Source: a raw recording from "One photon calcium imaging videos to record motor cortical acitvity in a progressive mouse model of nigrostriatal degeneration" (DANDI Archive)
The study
The authors record primary motor cortex (M1) activity repeatedly, at several ages, in MitoPark mice, which gradually lose nigrostriatal dopamine neurons, and in control mice during a reach-to-grasp task.

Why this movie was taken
It is one of many recordings in the collection, not chosen for its content, and may be uneventful. MitoPark mouse ncb2066, 18-week age point, freely moving; no reach times are given. M1 opposite the dominant paw, listed as layer 5 corticospinal neurons, is seen from the side through an implanted prism lens with a head-mounted one-photon microscope. Virally delivered CaMKII-GCaMP6f brightens as calcium rises when a neuron fires. Left: fluorescence at fixed contrast, with out-of-focus glow; any blood vessels look dark. Right: same field, local dF/F minus its 25 px blur (removes field-wide changes), each pixel zeroed at its 25th percentile, -0.4% (black) to +5.1% (white); active neurons are bright spots, but vessel edges can show with motion or width changes. Recorded at 20 Hz, 7 raw frames averaged per frame (0.35 s), so fast events are blurred; 0 to 59.45 s, an excerpt (raw frames 22569-23765 of 24645). No motion or bleaching correction. Scale not recorded; view may be rotated or mirrored.

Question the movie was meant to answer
How does activity of M1 neurons behave during a reach-to-grasp session at this age in this model, and which cells are active, when and where?

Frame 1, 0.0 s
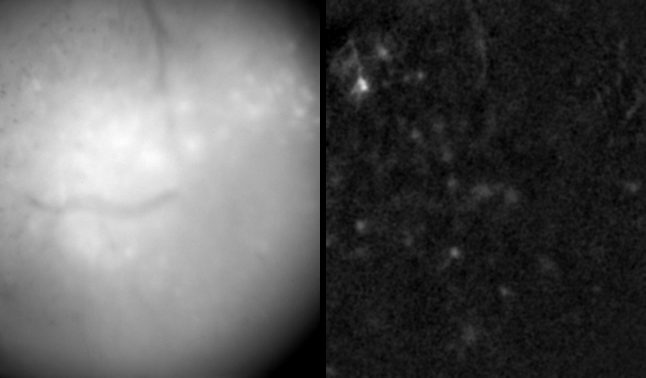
Excitatory neurons of forelimb M1 carry GCaMP6f here, and the listed population is layer 5 corticospinal cells, whose axons drive spinal circuits for reaching and grasping. Each spike burst lets calcium into the soma and dendrites, and the reporter brightens, then fades over hundreds of milliseconds as calcium is cleared. In MitoPark mice, mitochondrial failure slowly kills the midbrain dopamine neurons. From other work, 18 weeks falls within the period of progressive motor decline, when altered basal ganglia output and lost cortical dopamine could change how M1 cells are recruited. The recording asks which cells fire, when, and how much together.

At this moment activity is sparse. One neuron stands far above its own quiet level, with a triangular soma, a process rising from its apex and shorter ones flaring from its base. This is pyramidal architecture seen from the side, so calcium is probably raised in the apical trunk as well as the soma. Around a dozen rounder, weaker spots are probably other somata, modestly active, decaying or out of focus, while most of the field is near baseline. Blood vessels cross the tissue, and the faint line along one probably reflects slight motion or width change rather than firing. Whether the mouse is reaching is unknown.

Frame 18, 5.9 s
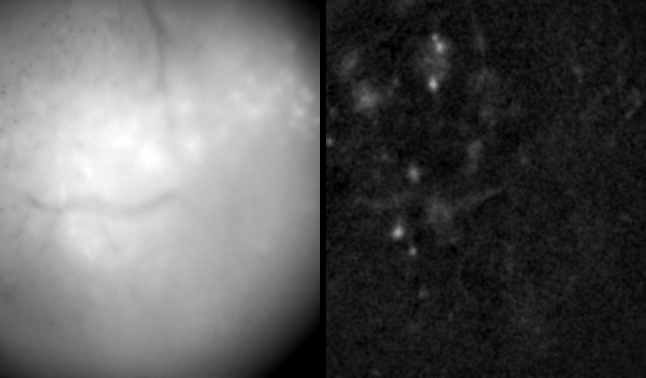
M1 activity passes from one small set of neurons to another, with a brief wider crest near 3 s rather than a lasting population rise. The pyramidal cell that led at the start peaks by 0.3 s, falls to about half by 1.8 s and is still visible near 3 s, and its apical process fades with it. That is slower than GCaMP6f's own decay after a brief burst, so its firing probably tapered off rather than stopping at once. By 2.1 s two neighbours brighten together and then fade over the next one to two seconds.

Around 3.1 s more cells are active than at any other moment here: one at the margin, a pair above the horizontal vessel, others beside the upper vessel and beyond the horizontal vessel's end. The tissue is nearly still, so this is probably a short co-recruitment, and most of it fades by 4.2 s. By 4.9 s another cell, nearer the upper vessel, is active, and at 5.9 s it has been joined by a companion, while separate cells light up on either side of the horizontal vessel.

The broad haze near the first pyramidal cell is probably out-of-focus somata or neuropil. The steadily bright cells on the opposite side show little transient activity, so baseline brightness does not predict firing. No behaviour is available to test whether this sequence accompanies movement.

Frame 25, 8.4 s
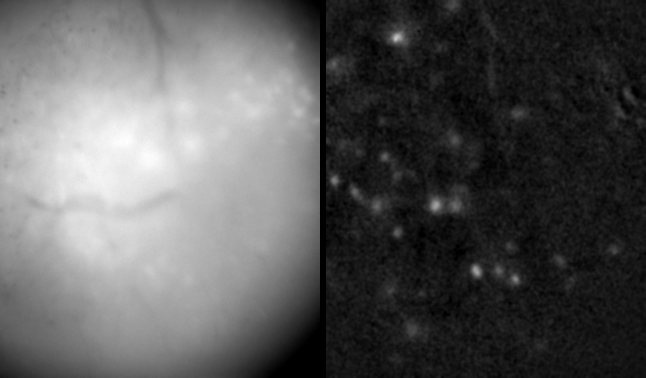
M1 turns over its active set again, and by 8.4 s more cells are active together than at 5.9 s. The pair near the upper vessel fades by about 7 s, while the neuron below the horizontal vessel stays bright to 7.0 s and then declines, suggesting a longer spike train. A string of small cells toward one end of that vessel is active by 7.7 s. Two adjacent cells at the vessel follow by 8.0 s, and by 8.4 s they have brightened, along with a trio deeper in the field and a cell far across it. The pair is rounded and strengthens as the vessel outline weakens, favouring firing over an edge effect.

Around 6.6 to 7.0 s, paired bright and dark rims appear around the steadily bright cells and the upper vessel sharpens, indicating tissue displacement. The mouse probably moved just before this recruitment, so these could be movement-related ensembles, but one coincidence cannot establish that or identify a reach.

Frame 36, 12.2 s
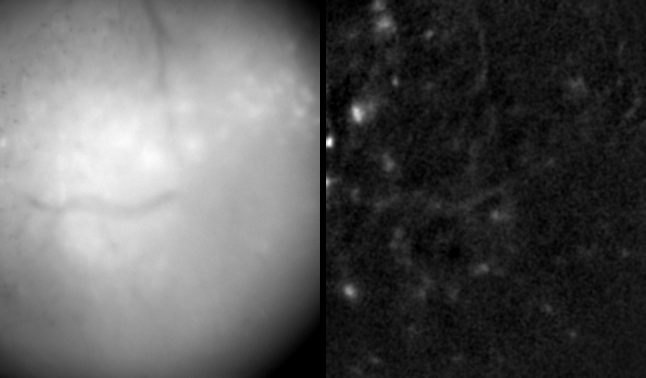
M1 lets the larger ensemble run down in stages and then hands activity to a different, smaller group. The pair at the horizontal vessel and the deeper trio stay bright through 9.1 s, then weaken. A neuron beyond the trio peaks later, near 9.8 s, as cells just below the vessel rise, and two near the upper vessel join by 10.5 s. By 11.5 s most are faint, so these cells probably fired in overlapping, staggered trains rather than one synchronous burst.

From 11.5 to 12.2 s, neurons at the margin opposite the steadily bright cells brighten sharply. One lies well inside the field, favouring firing; for those at the very edge, tissue shift could contribute.

Displacement rims around the steadily bright cells are strongest at 9.1 to 9.8 s and subside by 10.5 s, so movement probably overlapped the ensemble rather than only preceding it. The newest group brightens with weaker rims, so activity does not simply track displacement.

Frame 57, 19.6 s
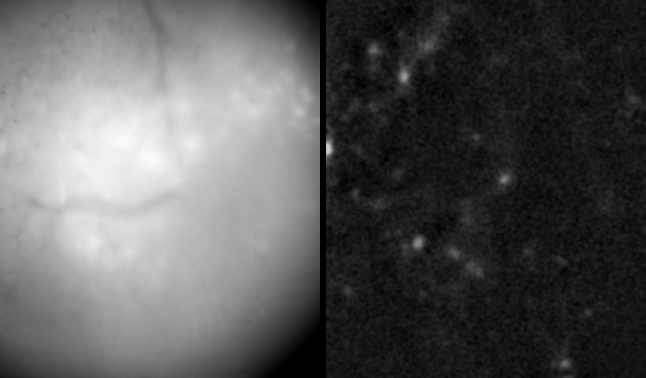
M1 sustains the margin group for several seconds, falls almost quiet, then recruits a largely different set. Two adjacent margin neurons trade activity: the one leading at 12.2 s dims by 13.3 s while its neighbour rises, dominating by 14.7 s. The other strong neuron, below the horizontal vessel near that margin, stays bright through 16.1 s and fades by 18.2 s, so it probably fired a prolonged train. Others join briefly: a deep cluster at 13.3 s, then a pair near the lower end of the upper vessel at 14.7 s, of which one cell decays slowly and its partner is lost by 16.1 s.

At 18.2 s displacement ripples return around the steadily bright cells although activity is near its lowest, which weakens any simple link between tissue motion and recruitment. By 19.6 s new cells are active near the upper margin, beyond the horizontal vessel's end and below that vessel. The edge signal also returns, slightly displaced, so it may be the same cell shifted or a neighbour.

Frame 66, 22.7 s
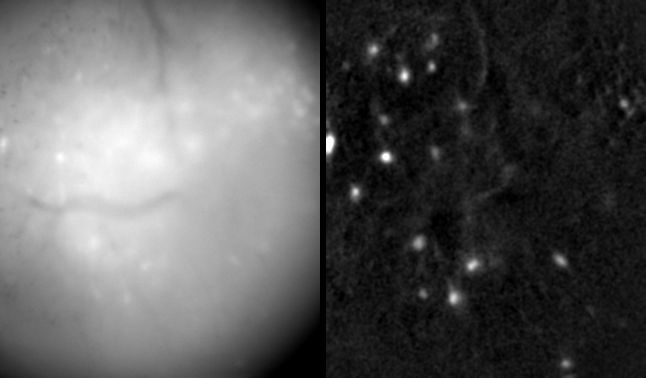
M1 builds its broadest co-active ensemble so far, in two waves. The cells near the upper margin strengthen first, and the brighter one peaks around 21.0 to 21.7 s before easing. A neuron cut off by the opposite margin climbs with them and stays intense to 22.7 s, one of the strongest signals in the field, and a deep neuron rises steadily from 19.6 s to a peak near 22 s. Both probably fire long trains. The neuron beyond the horizontal vessel's end fades by 21.0 s, while one below that vessel holds nearly steady, so the early cells follow different courses.

Two neurons between the opposite margin and the vessel rise together at 20.6 s, dim at 21.7 s and rebound more strongly by 22.4 to 22.7 s, suggesting two bursts under shared drive. A general focus loss is unlikely to explain the dip, because the upper cells are bright then. By 22.4 s the second wave adds neurons on both sides of the vessel, two more deep cells and one among the steadily bright cells.

Displacement ripples are weak at 22.4 s, and several members also brighten in raw fluorescence, so firing explains this recruitment better than motion. No reach can be identified.

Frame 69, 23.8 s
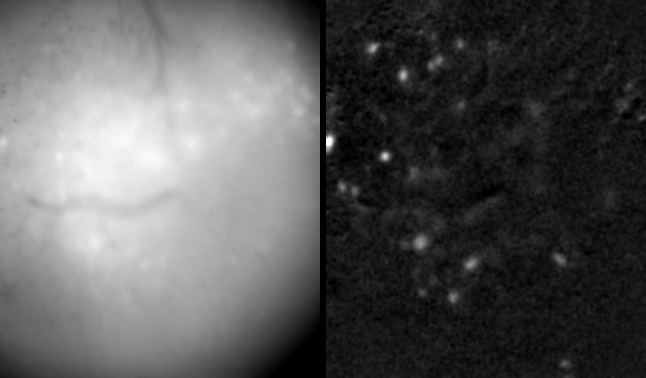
M1 lets the broad ensemble run down cell by cell, while a few neurons join late. The two neurons between the margin and the horizontal vessel both decline from 22.7 s. The one nearer the vessel started weaker and so disappears sooner, while its partner is still bright at 23.4 s. Their fall is as shared as their rise, fitting a common drive that has been withdrawn. Weaker members nearby are almost gone by 23.4 s and the brightest deep cells drop too.

The neuron just below the vessel has been fading slowly since about 21.3 s. At 23.8 s its bright spot broadens to one side, by more than the tissue has moved, so a second overlapping cell may be starting to fire. Near the upper margin, one cell appears at 23.4 s and another beside an already active neuron at 23.8 s; a faint neighbour also emerges next to the fading cell by the vessel.

Fading is already under way at 23.1 s, when displacement ripples are weak, so it probably reflects reduced firing and calcium clearance. Ripples and paired vessel edges return by 23.4 to 23.8 s, suggesting renewed movement, so the faint late arrivals are less certain.

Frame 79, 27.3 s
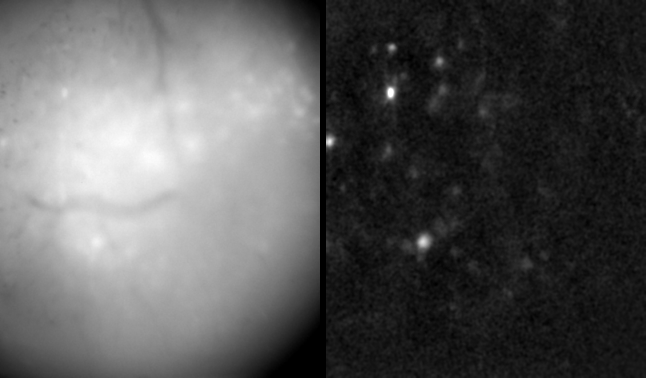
M1 narrows from a scattered ensemble to a few persistent cells, then recruits one new neuron strongly. Below the horizontal vessel firing passes between overlapping neighbours: the cell active since about 19 s fades, and from 24.1 s the peak lies most of a cell width to one side, although the tissue moves far less. This second neuron is distinct by 25.2 s and remains bright at 27.3 s. A companion and a lobe beneath it brighten at 24.5 to 25.2 s, then fade. The lobe could be a proximal dendrite or another overlapping cell, but it fades while the soma stays bright. Deeper members drop out in turn, and one that rises late, by 25.5 s, is faint at the end.

Near the upper margin, a cell that was a doubtful late arrival at 23.8 s strengthens by 24.8 s, with a neighbour, and outlasts the displacement signs, so it probably was firing. Another neuron beneath that group is faint at 26.6 s and intense by 26.9 to 27.3 s, also appearing in raw fluorescence. With ripples and vessel edges now weak, this rise is best explained by a fresh spike burst, showing that strong recruitment can occur when the tissue is nearly still.

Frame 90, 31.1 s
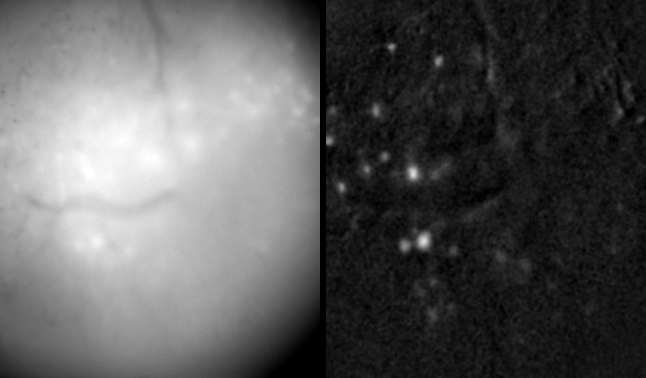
M1 lets its sparse activity ebb, then recruits a new ensemble on both sides of the horizontal vessel. The upper neuron that was intense at 27.3 s loses much of its signal by 28.0 s and is faint by 29.4 s, fitting a short burst followed by calcium clearance. Two neurons cut off by the margin instead peak around 28.0 to 28.3 s; the stronger declines slowly, suggesting a longer train.

The persistent neuron below the vessel is not firing at a constant rate: it dims through 29.4 s, then rebounds with an adjacent cell by 30.4 s, so the pair probably shares renewed input. Above the vessel, two neurons stand out at 30.4 s and weaken by 31.1 s, while another goes from faint to intense and appears in raw fluorescence.

The pair begins to brighten at 29.7 s, when displacement is slight. A brief displacement at 30.1 s then coincides with the jump of one cell above the vessel, eases at 30.4 s and returns at 31.1 s. Movement therefore overlaps this ensemble, although not all of it starts then, and it cannot be identified as a reach.

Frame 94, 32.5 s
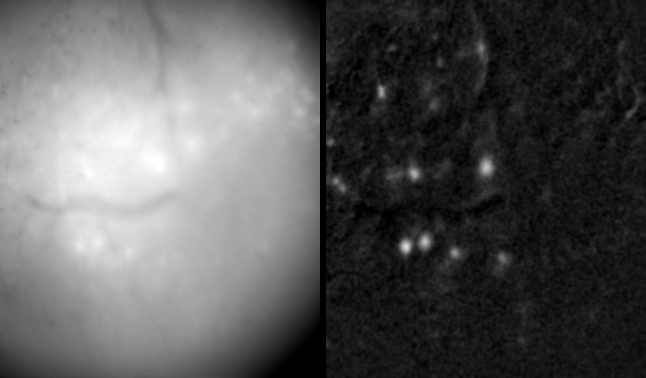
M1 shifts firing from the cells that led at 31.1 s to a new set along the horizontal vessel. The intense neuron above that vessel holds to 31.8 s and then declines. Meanwhile another, near the vessel's far end, climbs from faint at 31.5 s to one of the strongest by 32.5 s. Its steady rise over about a second, also visible in raw fluorescence, suggests a sustained spike train whose calcium is accumulating rather than one brief burst.

Below the vessel, the persistent neuron dims at 32.5 s while its neighbour strengthens from 32.2 s and matches it, so any shared input suggested earlier does not lock their firing. Two cells farther along the same side also brighten, whereas the deeper cluster and most upper cells fade.

Displacement ripples subside through 31.8 to 32.2 s while the new leader rises, favouring firing over motion. Vessel edges strengthen again at 32.5 s, making the small upper cell that appears then less certain.

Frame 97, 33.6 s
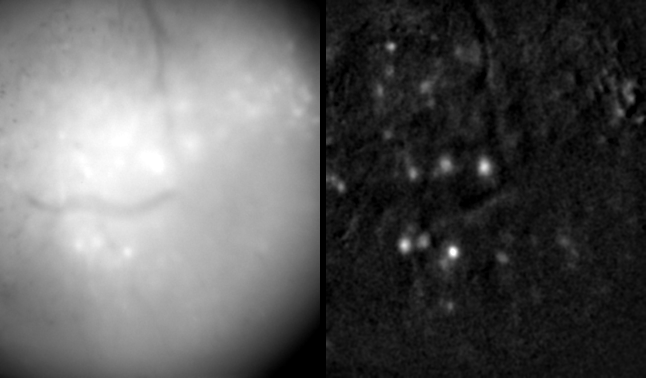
M1 keeps much of the same ensemble but shifts its lead again along the horizontal vessel. Below it, the third neuron in the row climbs at each step from 32.5 s to become the strongest cell by 33.6 s. It also brightens in raw fluorescence, so it is probably firing a sustained train. Of the adjacent pair, one cell holds its signal while the other drops by 32.9 s, and the neuron farther along declines too, so neighbours continue to follow separate courses. Above the vessel, the leader near its far end stays bright, while another neuron between it and a fading cell rises abruptly at 33.6 s, probably from a fresh burst.

The doubtful small upper cell remains visible at 32.9 s after the upper vessel's outline fades, which favours brief firing. Displacement ripples return by 33.2 s and strengthen by 33.6 s, and the horizontal vessel's edge contrast reverses, suggesting an opposite tissue shift. The third neuron's climb began before this, but the faint upper and deep spots at 33.6 s are less certain.

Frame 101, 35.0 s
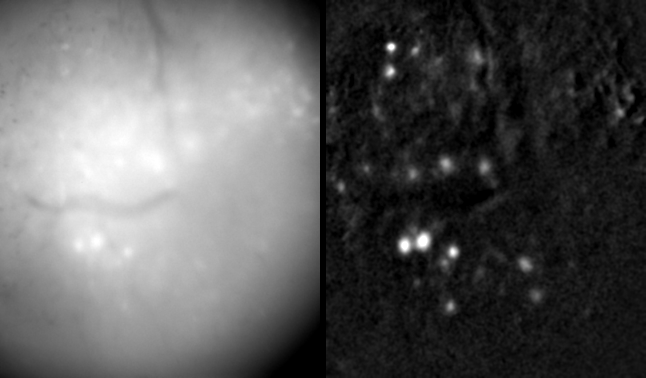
M1 returns its lead to the adjacent pair below the horizontal vessel while recruiting two separate groups, one near the upper margin and one deeper. The pair member that dropped by 32.9 s rebounds sharply between 33.9 and 34.3 s and matches its partner by 35.0 s. The partner also brightens, and both stand out in raw fluorescence, so renewed shared input probably drives both from different starting levels. The third neuron loses a little strength, while the leader near the vessel's far end declines gradually, consistent with slowing spike trains.

Near the upper margin, two small neurons strengthen together by 34.3 s, and a weaker neighbour joins by 34.6 s. The doubtful deep spot grows and persists, supporting firing, and two more deep cells become distinct by 35.0 s; several other faint spots from 33.6 s fade.

Displacement ripples and vessel edges persist while neighbouring cells rise and fall differently, so tissue shift alone cannot explain these changes.

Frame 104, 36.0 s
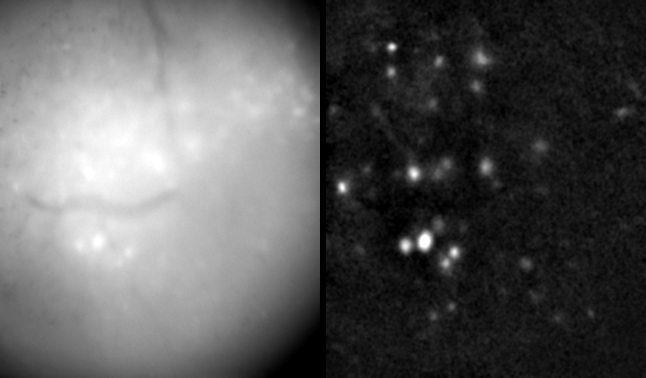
M1 keeps the dominant pair below the horizontal vessel active while shifting recruitment to two neurons above it and dropping the deep group. One climbs steadily beside the fading former leader, and another, at the margin near that vessel's end, strengthens mainly from 35.7 s. Both become discernible in raw fluorescence, so their spiking is probably increasing. By 36.0 s a faint, thin process runs from the first soma toward the upper margin. It is probably a dendrite, perhaps apical, carrying raised calcium, although alignment with other faint structures is possible.

Within the pair, one cell stays intense while the other declines. The third neuron remains active as its immediate neighbour strengthens, but the three deep cells fade at different rates. Near the upper margin, one of the two small neurons weakens as cells closer to the upper vessel emerge.

Displacement ripples and vessel edges largely disappear by 35.7 s while these rises continue, favouring firing over tissue shift and suggesting that recruitment can outlast head or brain motion.

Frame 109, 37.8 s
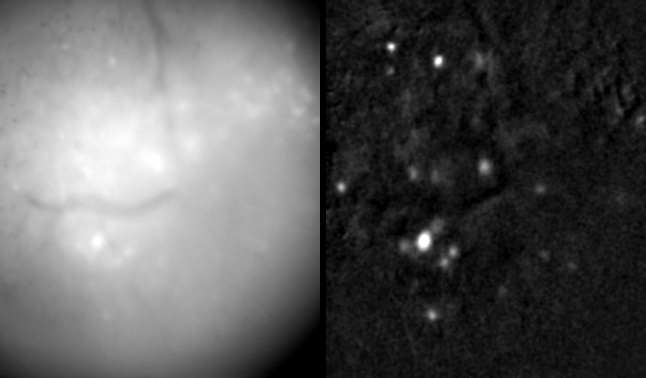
M1 carries its wide ensemble to a crest of strong signals near 36.7 s and then trims it, while one cell below the horizontal vessel keeps firing. That cell stays intense throughout, whereas its partner and the two row neighbours weaken, so adjacent neurons again follow separate courses. The neuron between the small upper pair and the upper vessel rises from faint to intense by 36.7 s and is still bright at 37.8 s. One of the upper pair strengthens with it and eases, and a deep neuron climbs to about 37.1 s. The two leading rises also appear in raw fluorescence, fitting new spike trains, perhaps with shared drive. Well over half of the cells active at 36.0 s remain detectable at 37.8 s, so the group is thinning rather than being replaced.

Above the vessel, the neuron with the thin process weakens from 36.7 s, while the one near the vessel's far end rebounds to about 37.1 s and declines again. The process's lower segment reappears at 37.4 s on the same course from that soma, which supports a dendrite; its fainter upward continuation may belong to another cell or neuropil.

Displacement ripples appear by 36.7 to 37.1 s, ease and return at 37.8 s. The upper neuron's rise starts by 36.4 s, before they are clear, favouring firing over motion.

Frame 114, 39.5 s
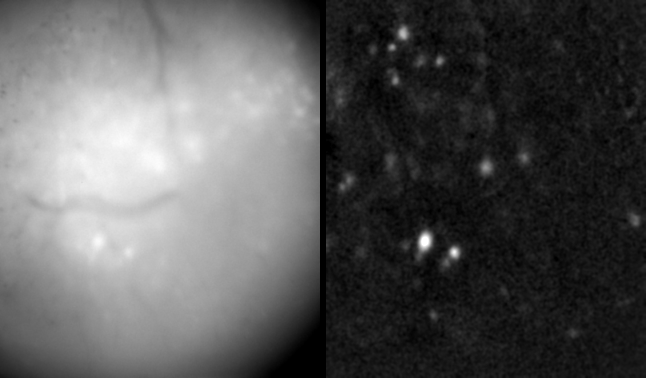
M1 keeps its dominant neuron below the horizontal vessel firing while small neighbouring groups around it change members. That neuron stays intense throughout, so spiking probably keeps replenishing its calcium. The third neuron in the row rises until about 38.5 s and then holds, also in raw fluorescence, while its immediate neighbour and the deep neuron fade.

Near the upper margin, the cell that led at 37.8 s declines gradually. A neuron beside it appears abruptly at 38.1 s and weakens by 38.8 to 39.2 s, fitting a short burst, and another nearer the margin climbs from 38.5 s to become the strongest there. The neuron near the vessel's far end stays active, joined by a companion from 39.2 s. A diffuse, elongated patch above the vessel comes and goes around 38.1 to 38.5 s, probably dendrites, neuropil or out-of-focus cells.

Displacement ripples subside after 37.8 s, so this turnover mostly reflects firing in nearly still tissue.

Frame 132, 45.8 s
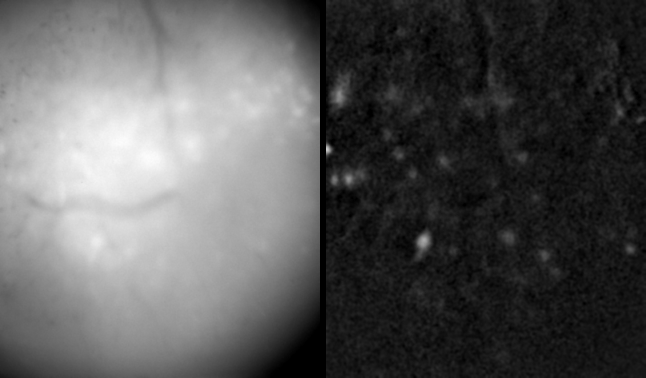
M1 expands its ensemble deeper into the field, lets it run down, then shifts recruitment toward the margin opposite the steadily bright cells. By 40.6 s, a chain of deeper neurons extends from the row below the horizontal vessel. Its farthest cell peaks near 40.9 s and a nearer one near 41.6 s, so they fire in staggered bursts; both weaken through 42.7 s and are almost gone by 43.7 s. The upper-margin leader peaks near 40.6 s and disappears by 44.8 s.

The dominant neuron dims slowly, so its spiking probably slackens. The lobe beneath it becomes round and outshines the soma by about 41 s, without a matching rise in that soma. The soma was brighter still at 37 s with no lobe. This favours an overlapping neuron over the proximal dendrite considered earlier, though a dendrite remains possible.

At 44.4 to 44.8 s, when few other cells are active, a diffuse patch and an edge signal strengthen at the margin. Both precede the clear displacement ripples at 45.8 s, favouring firing, although drift could contribute at the edge. The short row of cells emerging near the vessel at 45.8 s is less certain.

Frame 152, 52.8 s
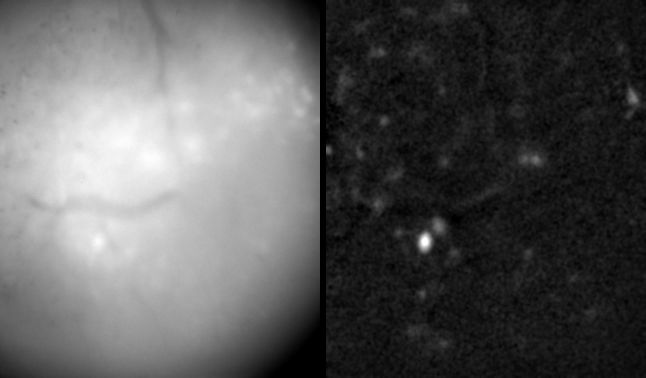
M1 briefly recruits a wider set around 46.2 to 47.2 s, then falls back to a few active cells while its persistent neuron below the horizontal vessel fires harder again. The crest comes during strong displacement and ends as that subsides, so its faint members are uncertain. One neuron above the vessel is nonetheless intense at 46.9 s, and another follows at 49.3 s in nearly still tissue, each fading over the next one to two seconds, fitting staggered short bursts.

The persistent neuron is moderately bright through 48.3 s, strengthens by 49.3 s, eases by 50.4 s and is brightest at 52.5 to 52.8 s, also in raw fluorescence, so it probably fires renewed spike trains. The lobe beneath it disappears as the soma brightens, further favouring a separate, overlapping cell. One neighbour flares around 50.0 s and fades; another, on the opposite side, is distinct at 52.8 s. The neuron beyond the vessel's end lasts longer, the margin patch declines slowly and the doubtful row near the vessel weakens.

Displacement returns at 51.8 s, during the persistent neuron's second rise, but its first rise occurs in nearly still tissue. A new signal among the steadily bright cells at 52.8 s could be firing or residual shift.

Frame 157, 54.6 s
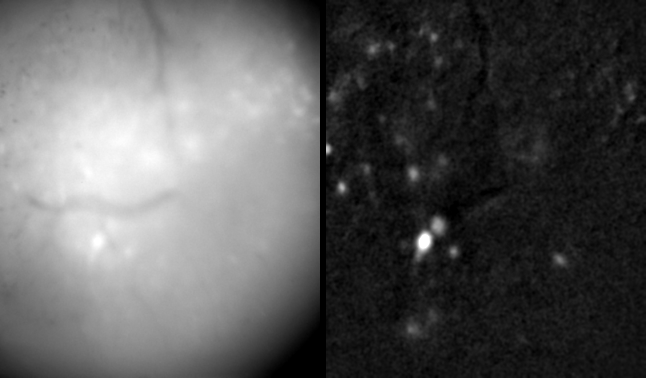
M1 keeps its persistent neuron below the horizontal vessel firing while it recruits a scattered ensemble in two steps. By 53.2 s a small neuron well above the vessel flares, then fades over the next second, fitting a short burst. The margin edge signal and a distant deep neuron rise by 53.5 s and last longer, so they probably fire trains. The persistent neuron's two neighbours and a deep cell below them also strengthen. By 54.2 s separate cells emerge above the vessel, and two become distinct by 54.6 s, one also in raw fluorescence.

A tapered tail reappears beneath the persistent soma from 53.9 s, this time while the soma is intense. It lies where the lobe lay at 41 s, so the overlapping cell is probably firing again, although a proximal dendrite remains possible.

The horizontal vessel's outline changes from bright to partly dark between 53.5 and 54.6 s, suggesting a reversed tissue shift. The compact new cells still favour firing, whereas the patch near the upper margin and the breaking-up signal among the steadily bright cells are less certain.

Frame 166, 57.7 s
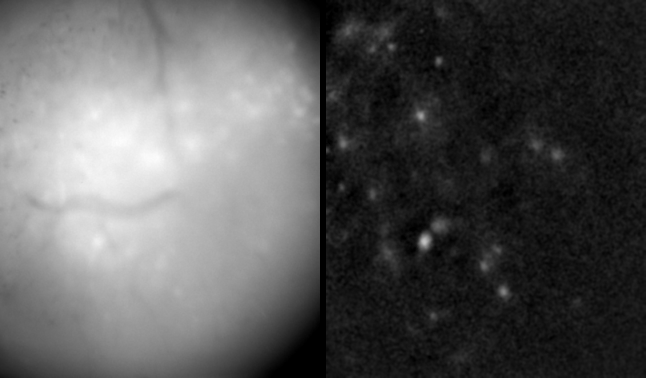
M1 completes its scattered ensemble, lets it run down over about two seconds, then begins recruiting another. By 55.3 s three small neurons near the upper margin are intense, and they fade largely in step from 56.0 s, suggesting shared drive that then withdraws. A deep neuron below the persistent cell outlasts its weakening companion before fading too. The persistent neuron peaks near 55.3 s, stays intense past 56.0 s and then dims steadily, so its long train is probably slackening. The tapered tail beneath it fades first, losing over half its signal between 54.9 and 56.0 s while the soma is still intense. That favours a separate overlapping cell over a dendrite of this soma.

Where the distant deep soma was active, a thin beaded line replaces it at 55.3 to 55.6 s and is almost gone by 56.0 s. The same line followed this soma's activity near 24.5 s, so the sequence is repeatable. It may be a dendrite carrying calcium, or several small sources.

The next set starts early: one deep neuron beyond the row is faint at 56.0 s and distinct by 57.4 s. By 57.7 s two neighbours, a neuron above the horizontal vessel and a pair beyond the upper vessel join it. Vessel outlines are weak then, favouring fresh firing.

